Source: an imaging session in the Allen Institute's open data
# A still image in a restless cortex: mouse V1 early in training

For an hour, a mouse looked at motionless stripes that now and then turned by a right angle. Its primary visual cortex (V1) did not tire of them. Up to a fifth of the neurons, most of them in the deeper imaged tissue, went on signalling the stripes strongly, and as a group they kept it up for as long as the stripes stayed.

They did so in two very different cortical states. In one, their activity was strong and steady. In the other, most of the population broke into bouts of a 3.4 Hz rhythm, and the signal fell by as much as half. One might expect the steady state to belong to a working mouse and the rhythm to one that has given up. It was not so. The mouse worked in both states and idled in both, and when it quit the task its cortex stayed steady for another eight minutes.

## The circuit and the experiment

Signals from the eye reach V1 through the thalamus. They arrive mainly in layer 4 and pass up to layers 2 and 3. Many V1 neurons prefer edges of one orientation, and some also care exactly where the light and dark bars fall, a property called spatial phase. The thalamus and cortex form a loop whose mode of operation changes with arousal and movement.

This session, from the Allen Institute, follows 3,193 neurons in one adult female mouse. They lay in eight planes, 58 to 324 µm deep, in a column 400 µm wide, and each was sampled 10.7 times a second. Excitatory and inhibitory neurons alike carried the calcium indicator jGCaMP8s, tethered to ribosomes to concentrate it in cell bodies. Activity is given as the percentage rise in fluorescence over baseline (ΔF/F).

The mouse was in the first stage of a change-detection task in which water must be earned (Groblewski et al., 2020). A static grating fills the screen, and a lick within a second of its turning brings a reward. Licking early postpones the change. There were four gratings: vertical and horizontal, each in two versions that, by the published protocol, have black and white swapped. Which pair was vertical is assumed from the usual display convention. The grating changed 257 times and stayed for 7 to 88 seconds, with no blank between. Licks were available for this account, but rewards, running speed, pupil size and eye position were not.

## 1. The cortex and the mouse change state on different schedules

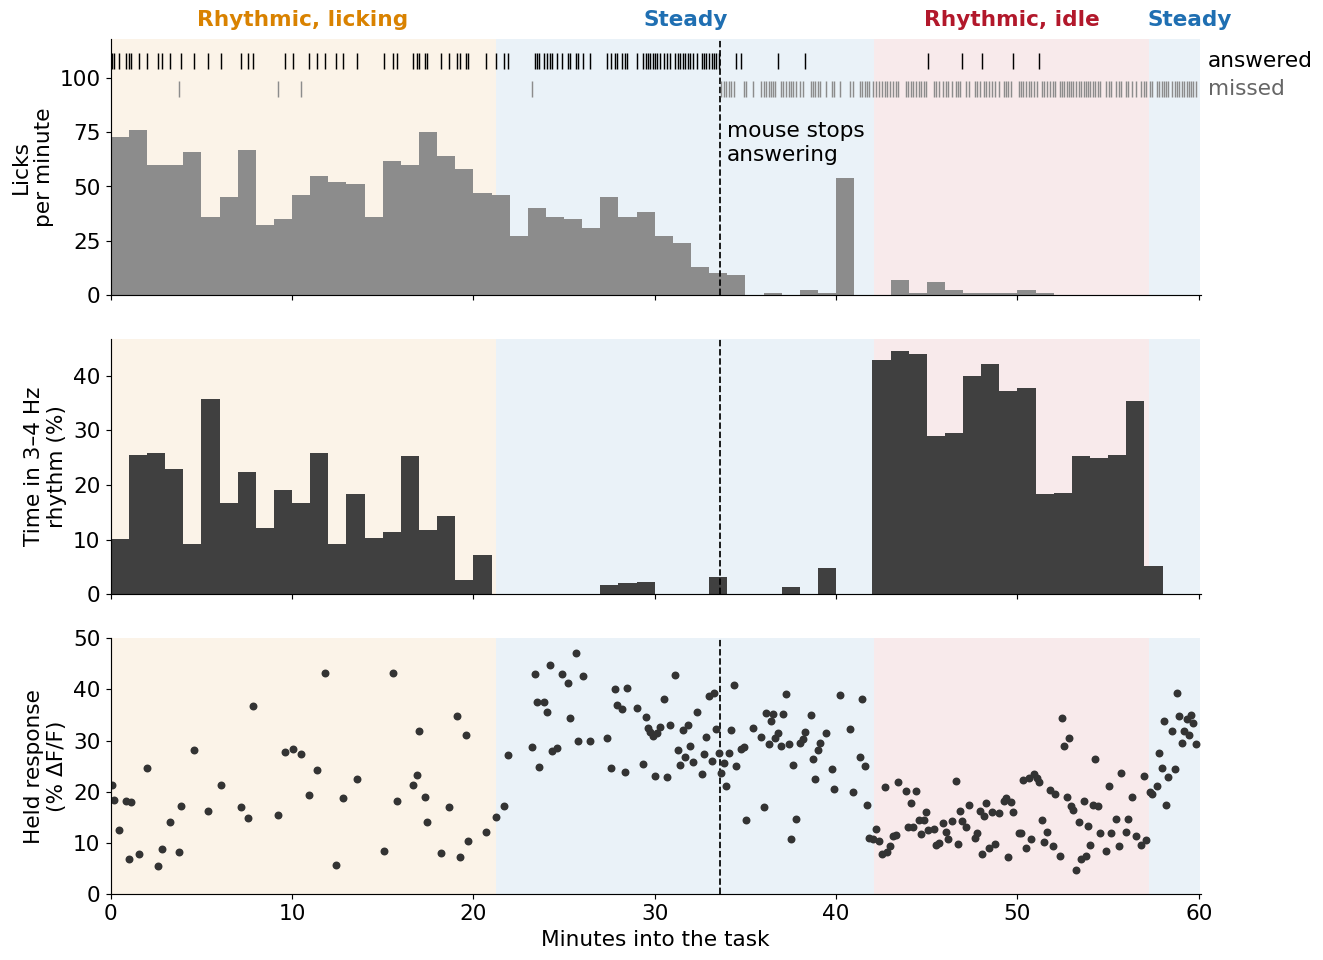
For the first 34 minutes the mouse answered 95 of 99 changes, with a median delay of 0.30 s. Then it stopped, and answered only 9 of the remaining 158.

The cortex divided the hour differently. For the first 21 minutes it spent 17% of its time in bouts of rhythm. The mouse was impulsive then, starting a burst of licks about every 2.7 s. It answered 42 of 45 changes, although its habitual licking alone would have caught 60%. Next the rhythm all but vanished, filling 0.5% of the time. In this steady state the mouse did its best work, answering 53 of 54 changes when chance would have given 17%.

When the mouse quit, the cortex stayed steady, with rhythm only 1% of the time. At 42 minutes the rhythm returned abruptly, and it filled 33% of the next quarter of an hour. At 57 minutes it disappeared again, without a single lick.

Willingness to work and the state of V1 were therefore separable in this animal. A plausible guess is that thirst governed the first, while running or general arousal governed the second. The steady state may simply be the mouse running. Whatever the cause, the missed trials of this one session came from two very different cortices.

## 2. A 3.4 Hz rhythm grips most neurons, and breaks off at licks

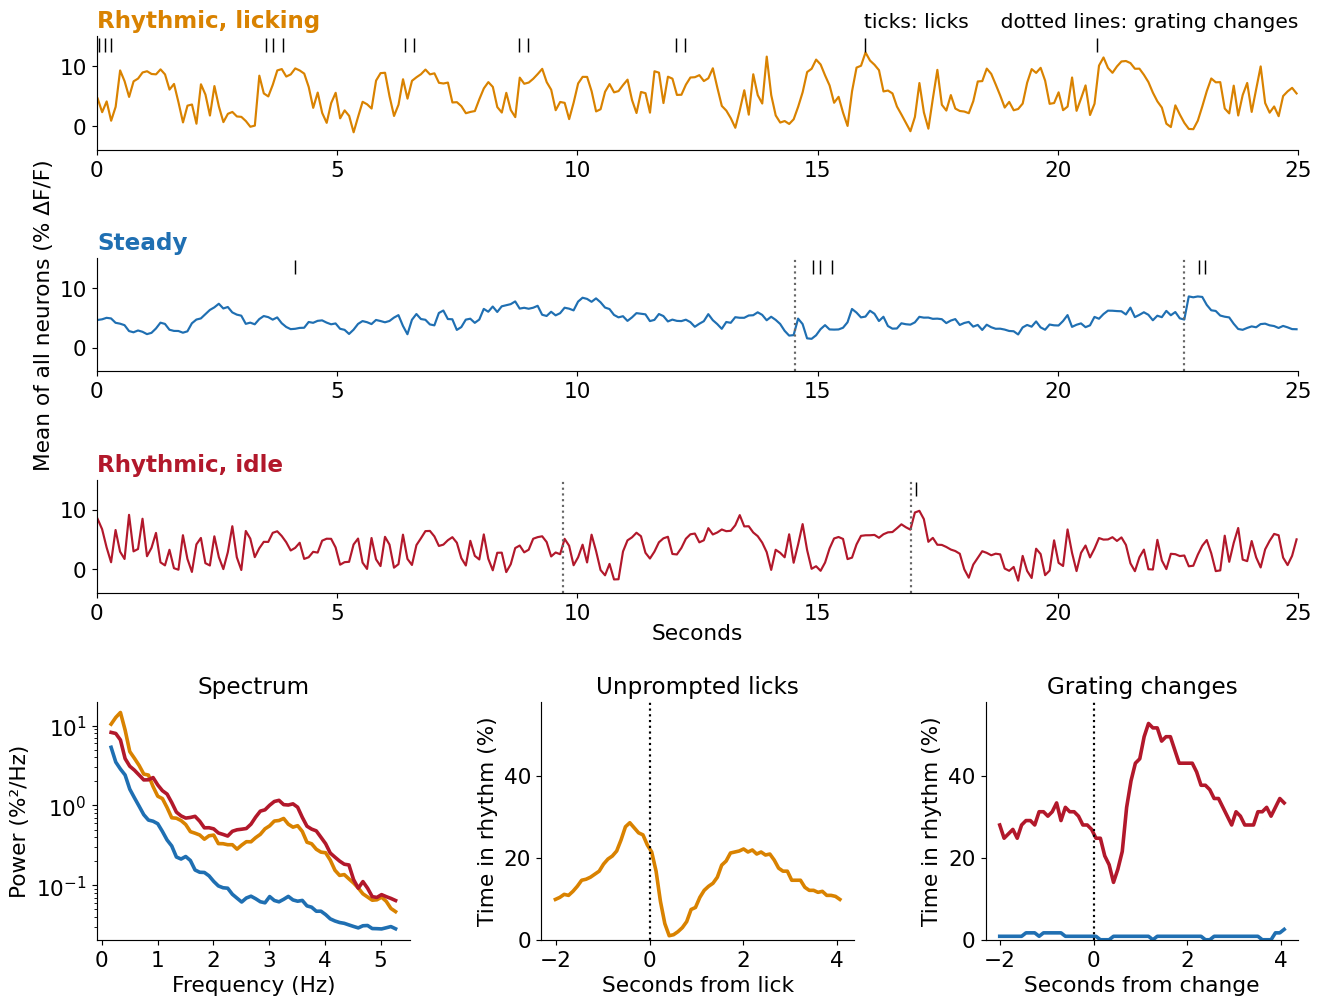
The rhythm came in 444 bouts with a median length of 1.1 s, or about four cycles. None outlasted 5 s. In the late, idle period, power near this frequency was twelve times that of the steady state. Then 92% of neurons followed the rhythm more closely than chance allows, or 68% with the glow of the surrounding tissue subtracted in full. On that stricter count, the share grew from about half near the surface to 86% in the two deepest planes. Bouts were times of reduced activity: average ΔF/F was about 40% lower inside them than between them.

Breathing or heartbeat can shake an image rhythmically, but this rhythm behaved like neural activity. Shaking would brighten some cells and dim others, whereas virtually all the rhythmic cells rose and fell together. A tuned cell oscillated about 1.4 times more strongly under its best grating than under its worst. The timing across planes also fitted a true 3.4 Hz signal, and not a faster heartbeat sampled too slowly.

The rhythm was tied to both action and vision. In the early period it built up before an unprompted lick, filled only 4% of the time just after, against 16% expected, and was back two seconds later. On average, 64% of neurons became more active at such licks and the population mean rose by 2.5% ΔF/F. The rise was three times larger when the lick followed a bout than otherwise, and the same act in the steady state added only 0.2%. Much of what looks like a licking signal in V1 may thus be the cortex briefly leaving its rhythmic state.

In the idle period, a grating change first interrupted the rhythm and then provoked it. Rhythm filled 29% of the time before a change and 48% one to two seconds after. In the steady state, identical changes provoked almost none.

Electrical recordings have described a 3–6 Hz rhythm in the V1 of awake, immobile mice. It is strongest in layer 4 and resembles the primate alpha rhythm (Senzai et al., 2019). It has been tied to the loop between thalamus and cortex (Nestvogel and McCormick, 2022), and it reduces the responsiveness of cortical neurons (Einstein et al., 2017). This is very probably the same rhythm, seen here in thousands of cell bodies at once. It did not seem to blind the mouse. Of 12 early changes that arrived on the heels of strong rhythm, 10 were answered, with a median delay of 0.32 s against 0.29 s for the others.

## 3. A fifth of the neurons hold a strong signal of the image

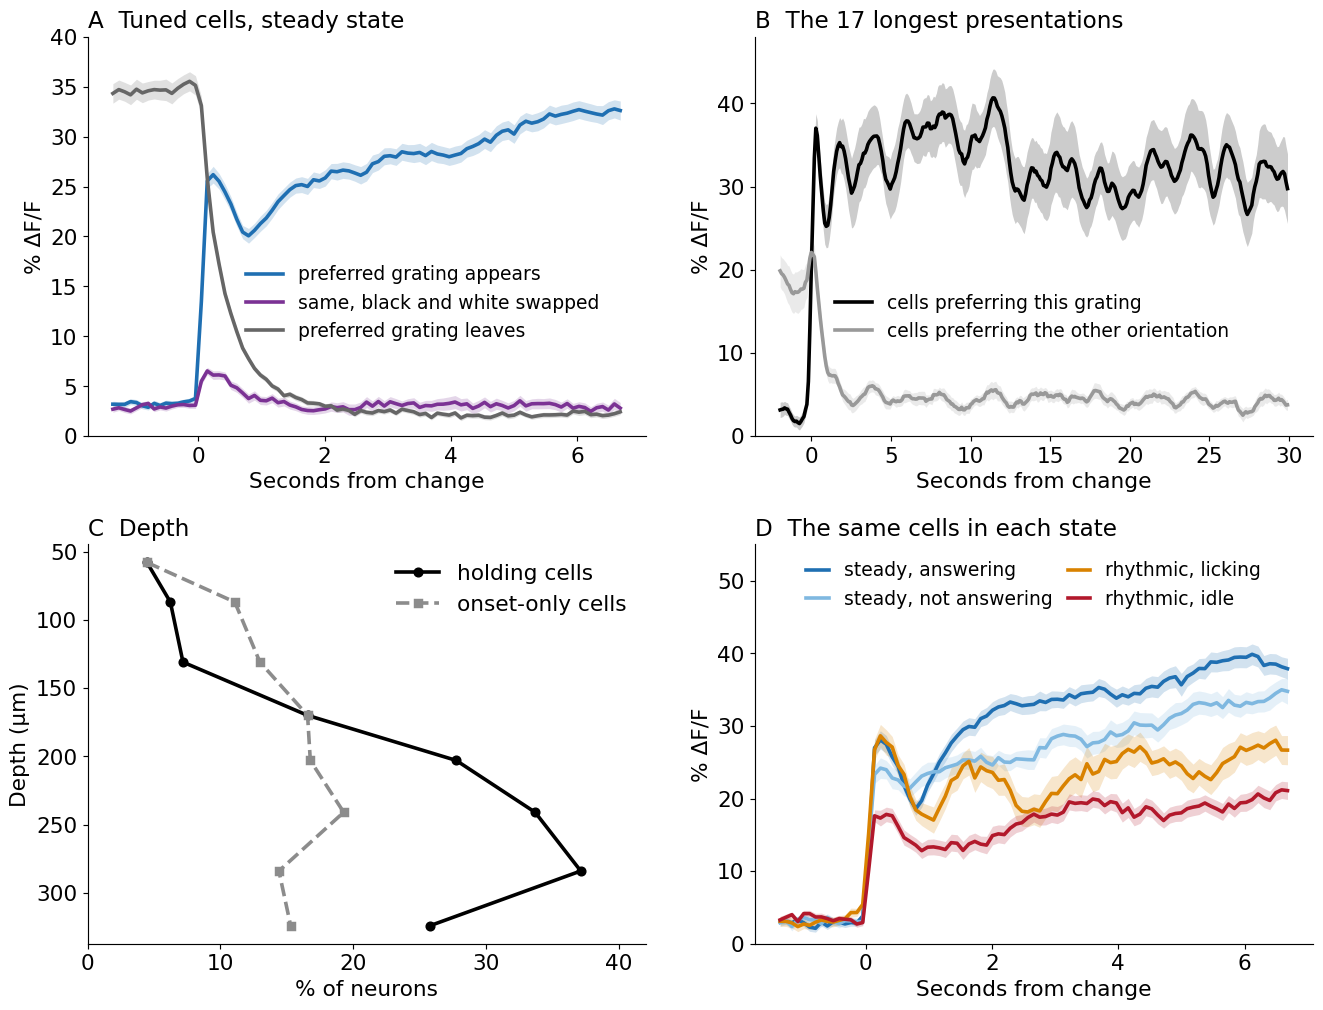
In the steady state, 661 neurons (21%) were still strongly and selectively active 2 to 6.5 s after their preferred grating appeared, at least 10% ΔF/F above their median response. Shuffling the trials left about 0.1% that passed the same test. Call these holding cells. They were the strong end of a continuum, since about 70% of all neurons showed some lasting preference. About 15% of neurons, the onset-only cells of panel C, responded strongly at the change but held weakly or not at all.

Holding cells were as particular about phase as about orientation (panel A). On trials not used to choose them, they averaged 29% ΔF/F for their preferred grating and 3% for the other orientation. The preferred orientation with black and white swapped also gave just 3%. The four gratings therefore engaged four largely separate groups, of 138 to 200 cells each. Among all cells that strongly favoured one grating over the other orientation, the swapped version evoked less than a quarter of the preferred response in 70%, and more than half in only 16%. Most thus behaved like classical simple cells, which add up light and dark over fixed parts of the retina.

The signal barely faded (panel B). Across the 17 presentations longer than 30 s, strongly tuned cells averaged 34% ΔF/F at 2–7 s and 33% in the final five seconds. When the grating left, their fluorescence halved in about 0.3 s, so the plateau was not lingering indicator. Any single second of population activity revealed the orientation on the screen virtually without error, and the exact grating 94% of the time, where chance is 25%.

The cells did adapt at first. Their fluorescence climbed over several seconds, but the firing inferred from it was a brief burst followed by a plateau at a third to a half of the peak. Yet the plateau lasted. The likeliest source is continuing drive from the thalamus, perhaps refreshed by eye movements. The longest presentations were those the mouse prolonged by licking, 13 of them in the early period, so they show a restless animal and probably a moving eye.

## 4. The lasting image is strongest deep

Holding cells made up only 6% of neurons at 58–131 µm, but 31% at 203–324 µm (panel C). The share rose most steeply between 131 and 203 µm and peaked at 37% at 284 µm. Onset-only cells were spread more evenly, at 11% above and 17% below.

Imaging quality varies with depth, but it explains only part of the gradient. A measure of reliability that ignores response size gave 7% above and 28% below, with or without correction for surrounding tissue. Among cells with similar noise the gap narrowed but remained, at 7% against 19%.

Both the share of neurons that respond to gratings and the size of their responses are known to roughly double from upper layer 2 down to layer 4 (O'Herron et al., 2020). The still image followed the same rule. Counting any lasting preference, however weak, the share rose from 47% above to 87% below. The deeper planes probably include layer 4, although the layers were not confirmed anatomically. One reading is that cells near the thalamic input keep a running copy of the scene, while stronger adaptation or inhibition leaves the upper layers with a fainter one.

## 5. The rhythmic state cuts the held signal by up to half and changes who is active

Cortical state mattered more to the held response than task engagement did (panel D, and the bottom row of the first figure). Take the cells that were strongly tuned over the whole hour. Measured as the lead of the matching cells over cells preferring the other orientation, their response was 19% ΔF/F in the early rhythmic period. It rose to 32% in the steady state while the mouse worked and averaged 27% after it quit, a gradual slide with no step at the moment of quitting. It fell to 15% when the rhythm returned, then recovered to about 29% in the last three minutes.

That recovery argues against bleaching or fatigue, and the focal planes ended within 1 µm of where they began. Nor was the loss confined to the bouts. In the idle period the response was 8% during bouts and 19% between them, still well below its steady level.

The switch was more than a turning down of volume. In the idle rhythmic period, 14% of neurons were less active than both before and after it, by at least 3% ΔF/F, but 12% were more active. Comparable divisions of the steady period gave 1–3% each way. Cells that changed on entering the state changed back on leaving it (correlation 0.85). More than half of those that fell were holding cells, and the losses were concentrated deep: 26% of neurons fell at 284–324 µm, against 5% in the upper three planes. The pattern of grating responses in the two rhythmic periods was also more alike (correlation 0.70) than either was to the steady periods (0.52–0.59), although they lay at opposite ends of the session.

The rhythmic cortex still carried the image. With thousands of cells to draw on, the exact grating could be read about equally well in the idle and steady states, at 94% and 95%. Small groups showed the cost: 50 random cells gave 80% when idle and 91% when steady. The population's brief response to a change did not simply follow the state. It was 5.5% ΔF/F in the early rhythmic period, 3.2% in the steady state and 2.2% when idle. Licking and reward may account for part of that early excess.

Locomotion is known to shift V1 neurons from transient towards sustained responses (Horrocks et al., 2024). The steady state may be that shift extended over many seconds, with the thalamus relaying its input continuously. Changes in pupil size or gaze could also contribute.

## 6. Under vertical stripes, the active group jumps while the screen stays still

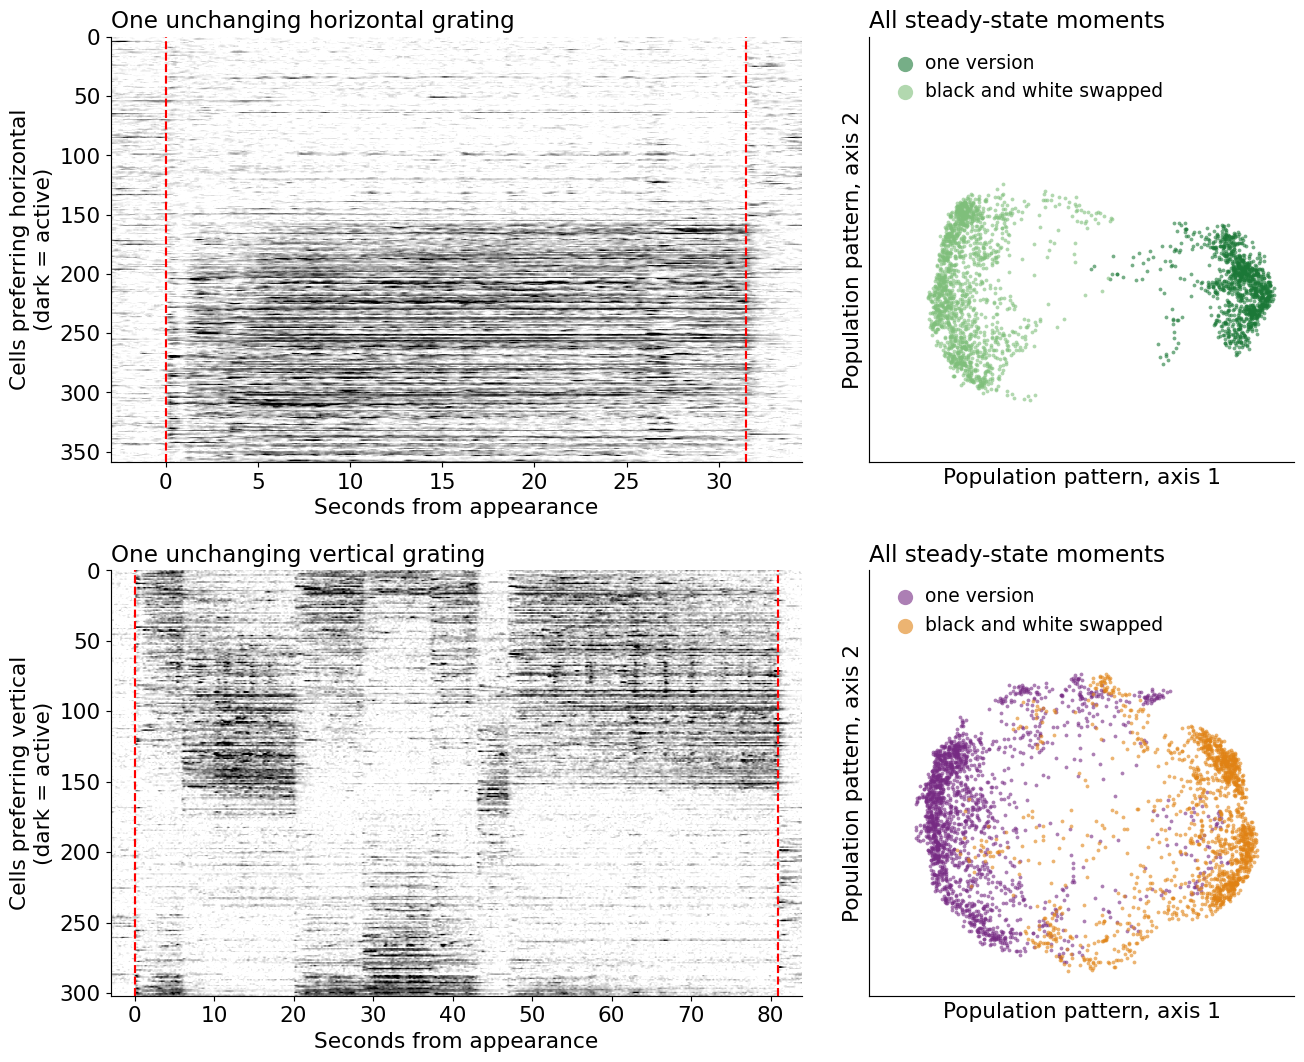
The two orientations were not held in the same way. Under a horizontal grating, one group of cells usually switched on and stayed on. Under a vertical grating, one group could be active for ten seconds and then hand over to another within half a second, with no change on the screen. The lower example shows an especially restless presentation.

In the steady state the patterns were orderly. When each moment of activity is drawn as a point, with similar patterns close together, the horizontal gratings form two separate islands. The vertical gratings form a ring. Each version has a home on one side, but activity travels around the rim and sometimes reaches the other version's home.

Jumps of more than a sixth of a turn occurred 3.8 times a minute under vertical stripes and 1.1 times under horizontal ones. Over the whole session, one second of activity distinguished the two horizontal versions 99.8% of the time, but the vertical versions only about 89%. The wandering was shared through the column. Separate sets of cells, at 203 µm and above and at 284 µm and below, typically agreed on the position around the ring to within 10 degrees, against 45 when mismatched in time.

Eye movements are the probable cause. In head-fixed mice, 97% of saccades are roughly horizontal, and they average about 7 degrees of visual angle (King et al., 2023). A sideways glance slides vertical stripes across a receptive field but leaves horizontal stripes much as they were. Phase is a circular quantity, so phase-selective cells should trace out exactly such a ring. Movement of the brain under the microscope would have no reason to favour one orientation. The jumps also tended to accompany action: 57% fell within a second of a lick, where 30% would be expected.

Without eye tracking this remains an inference. If it is right, these neurons report the stripes as they lie on the retina, with little correction for gaze. Some of their apparent unreliability would then be accurate reporting of a moving eye.

## 7. The code is sparse and has no local map

At any moment, about 6% of neurons were in a clear calcium event. The median neuron had 2.5 events a minute, and the middle 80% of neurons ranged from 0.3 to 6.3. A typical event peaked at 40–50% ΔF/F and lasted 0.75 s. Only 2% of events outlasted five seconds, but these made up 15% of all active time. The busiest tenth of the neurons supplied 36% of that time.

The four groups of holding cells were thoroughly intermingled. Two cells in different planes, offset sideways by only 15–50 µm, shared an orientation 49% of the time. If they did, they shared a phase 51% of the time. Chance is 50% for both, and cells far apart did no differently.

Shared fluctuations depended a little on distance and more on preference. Under horizontal gratings in the steady state, the correlation between cells in one plane fell from 0.05 at 20–50 µm to 0.03 beyond 200 µm. Cells preferring the same horizontal grating correlated at 0.08, and cells preferring opposite versions, which were seldom driven together, at almost zero. Common input from the same part of the retinal image, or selective connections among similar cells, could each produce this.

## What the session suggests

In this mouse, V1 kept a continuous, phase-specific record of a still scene, most strongly in its deeper imaged cells. The strength of that record depended on a cortical state that the share of changes answered did not reveal. The task itself asks for much less: only that the mouse notice a turn. When the mouse stopped answering, the population's response to a change was scarcely altered (3.5% ΔF/F before, 3.0% after). V1 was still reporting the turns that the animal now ignored.

These are observations from one hour in one animal, with only three switches of state. They cannot show whether training created any of these properties, or whether the holding cells and the cells favoured by the rhythmic state belong to distinct molecular types.

